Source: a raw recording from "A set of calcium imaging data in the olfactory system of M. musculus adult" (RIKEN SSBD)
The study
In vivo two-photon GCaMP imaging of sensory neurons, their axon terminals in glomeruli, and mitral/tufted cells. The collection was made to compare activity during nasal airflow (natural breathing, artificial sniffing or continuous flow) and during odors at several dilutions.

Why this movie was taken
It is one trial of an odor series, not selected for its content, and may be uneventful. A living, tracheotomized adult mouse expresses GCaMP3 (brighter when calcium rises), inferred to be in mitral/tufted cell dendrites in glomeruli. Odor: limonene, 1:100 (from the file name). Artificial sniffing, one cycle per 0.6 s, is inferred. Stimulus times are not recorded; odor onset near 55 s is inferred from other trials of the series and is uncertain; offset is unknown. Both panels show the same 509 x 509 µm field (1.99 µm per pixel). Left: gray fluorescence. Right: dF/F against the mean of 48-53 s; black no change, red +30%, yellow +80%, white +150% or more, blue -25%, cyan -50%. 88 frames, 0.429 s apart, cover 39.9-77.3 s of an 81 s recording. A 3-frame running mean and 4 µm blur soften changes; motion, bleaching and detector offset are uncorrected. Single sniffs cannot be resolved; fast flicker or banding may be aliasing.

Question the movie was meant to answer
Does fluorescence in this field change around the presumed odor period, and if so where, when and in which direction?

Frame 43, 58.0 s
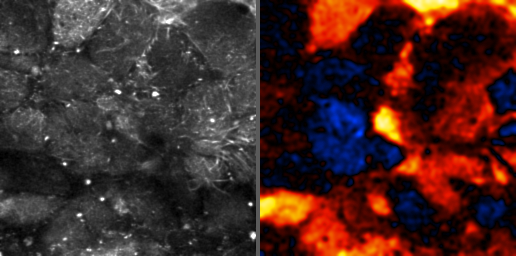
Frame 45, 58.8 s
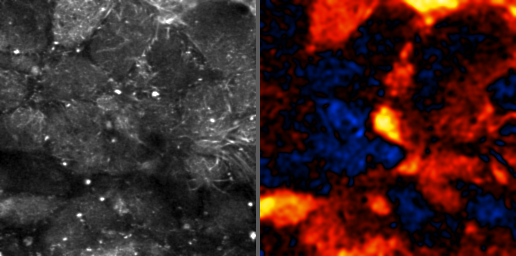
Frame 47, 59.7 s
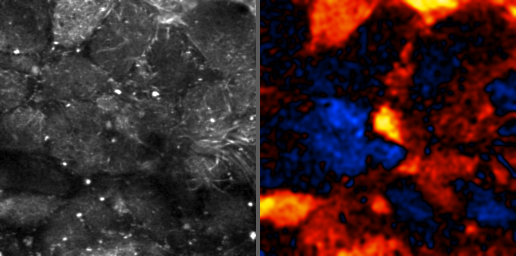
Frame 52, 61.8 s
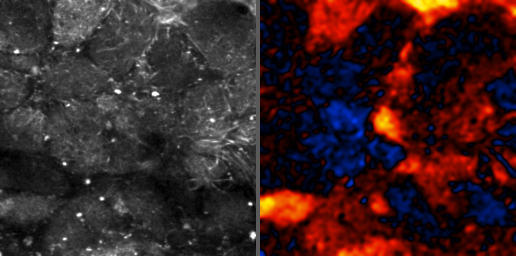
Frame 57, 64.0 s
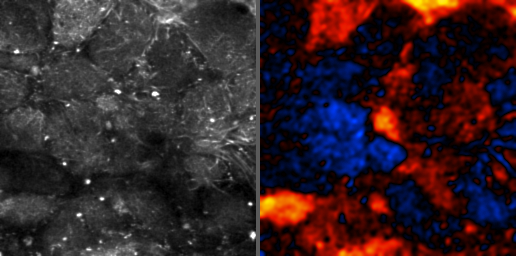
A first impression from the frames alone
Two adjacent suppressed domains follow different time courses and part ways after the odor. Seen: the central glomerulus dips from 55.4 s, whereas the wedge is neutral to slightly raised until about 56.2 s and is clearly low only by 58.0 s. Both stay low with sharp borders until about 67.4 s. At 67.8 s the central dip is already shrinking while the wedge remains low. Afterwards the wedge rises above baseline (70.9, 75.2 and 76.4 s) while the central glomerulus sinks again. Inference: a single shared inhibitory pool or a common loss of airflow drive cannot easily give different onsets and opposite after-effects. The wedge resembles inhibition with rebound; the central glomerulus resembles a lasting loss of input or longer inhibition.

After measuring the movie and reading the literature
Two neighboring smell units suppressed, then diverge afterward
In three of three limonene trials in one mouse, two touching patches of the olfactory bulb both dimmed during the odor, and afterward one stayed dimmer than before while the other became brighter than before.

What cannot be shown comes first. There are no blank trials, other odors or stimulus times, so a link to limonene rather than airflow is inferred. One part of the observation, later release of the wedge, holds in only 1 of 3 trials. The late wedge onset and the central after-dip are each confounded, as described below.

What is seen: limonene brightens much of this olfactory bulb field, but a large central glomerulus and a small wedge beside it dim. In 3 of 3 trials they end with opposite signs. The wedge core is 9 to 15% above baseline at 70-77.4 s, the central glomerulus 8 to 10% below. Their difference is 18 to 27 points, against at most 7 points in any pre-odor window of similar length. The rebound fills the same pixels as the suppression (594 of 681). Of 131 suppressed test discs, ten rebound in every trial: eight on the wedge and two at the left frame edge.

Onset also looks different. The central glomerulus is already low at 55.4 s, whereas the wedge first rises by 8 to 15% and falls below baseline near 58 s. By half-plateau time the lag is present in only 2 of 3 trials. The wedge is squeezed between tissue that brightens by more than 100%, and stray light estimated from other suppressed tissue (3-19%) is as large as the rise in its core (5-12%). Residuals favour a true lag in 12 of 12 fits, but I do not count it as shown.

Stray light cannot explain the overshoot: it is strongest in the core, comes after the neighbours fade, and mixtures of neighbouring signals predict the wrong sign. Drift could explain much of the central dip: a straight extrapolation accounts for all of it, an exponential one for little in two trials. Movement was 0.3 pixel or less and fine texture was stable. Frame averaging and blur are too brief and too small to create the overshoot.

The best reading, an inference, is two neighbouring glomerular units with different response programs. The mechanism is untested. Different time courses do not require different inhibitory pools, since one shared inhibition acting on different sensory drive would do.

The nearest opened paper, PMC3578271, reports rebound after odor inhibition in 4 of 7 juxtaglomerular neurons. PMC8474650 reports suppressed, off and polarity-changing M/T glomeruli, and PMC8059884 favours input dynamics as a major source of diversity. This is a repeatable example of known kinds of response; only the opposite after-effects in one adjacent pair were not found in print. The source paper could not be read.

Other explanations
1. Spill of neighbour light hides early wedge suppression, so onsets may be equal. For: rim rises more than core; the mixture fit explains 78-88% of odor-period variance; estimated spill is as large as the rise. Against: at 7-14 px from excited tissue the wedge is +6 to +12% where other suppressed tissue is -6.5 to +1.9%; residuals are positive in 12 of 12 fits. About 45% for the onset delay, under 5% for the overshoot.
2. Drift or bleaching makes the central dip. For: central falls 0.4-0.8%/s before the odor, field 0.1-0.3; linear extrapolation predicts -15/-20.5/-10%, at or beyond the observed -10/-8/-10%. Against: an exponential fit predicts only -2/-15/-1%, and central rises slightly after 70 s (+0.2 to +0.4%/s) instead of falling; early and late maps do not match (r -0.28 to 0.10). About 40% for a substantial part. Drift would make the wedge overshoot larger in linear fits, not smaller.
3. Spontaneous wedge change. Against: 3 of 3 trials, same place. About 5%.
4. Motion or focus. Against: checks. About 5%; slow z drift not excluded.
5. Airflow or valve change rather than odor. Needs blanks; not runnable. About 10-15%.
6. Different mechanisms in the two domains, as first inferred. About 25%, untested.

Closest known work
Nearest: PMC3578271 (opened at passages), mouse bulb in vivo. Odor-inhibited juxtaglomerular neurons resume firing quickly at offset, 4 of 7 rebound above the pre-stimulus rate; 11% of responding glomerular regions are inhibited. Same: inhibition with rebound in only some units. Different: single juxtaglomerular neurons, not adjacent M/T glomeruli.

PMC8474650 (opened at passages): two-photon M/T glomeruli; 62 of 500 measurements show complex dynamics, including on-and-off, off, polarity change and suppression. Same: such diversity in M/T glomeruli. Different: the passages read do not compare adjacent suppressed glomeruli or show suppression followed by sustained overshoot.

PMC8059884 (opened at passages): suppressive and biphasic signals; suppressive M/T calcium is very rare in glomeruli with excitatory glutamate signals. Different: no post-odor comparison in the passages read.

PMC11908152 (opened at passages): suppressed M/T glomeruli and interglomerular inhibition, by concentration, not offset.

PMC3610170, PMC5719977 (opened at passages): M/T time courses and adaptation; no matching result seen. PMC8275716: M/T inhibitory responses, no rebound match. PMC4219419: no match for the words searched.

Left as new: only the paired, adjacent, opposite after-effects, in one pair in one animal.

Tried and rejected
- Late wedge release as a general property: rejected, 1 of 3 trials.
- True early excitation of the wedge: not established; estimated spill 3-19% vs rise 5-12%.
- Overshoot as spill: rejected.
- Overshoot as a property of all suppressed tissue: rejected, 10 of 131 suppressed discs, 8 on the wedge. The left-edge spot (+25% near 68 s, then about +10%) is dim, at the frame edge and unverified.
- Wedge rise as unique: rejected; a lower-right suppressed domain at (227,206) also rises (+8% at 56.0-56.4 s) before falling, without lasting overshoot.
- Central dip as certain after-effect: not established; linear and exponential drift fits disagree.
- Uniform central suppression: rejected; upper part falls faster than lower (-19/-14/-8% vs -7/-6/-6% at 56.0-56.4 s). The region may hold more than one unit.
- Averaging or excerpting: the 3-frame mean blurs onset by about 0.4 s and the blur mixes borders by a few micrometres; neither can make a 7-s, 3-of-3 overshoot that is strongest in the core. The movie ends at 77.3 s, so full recovery is unseen.
- Not runnable: blanks, other odors, raw unsmoothed data, glutamate imaging, drug block.

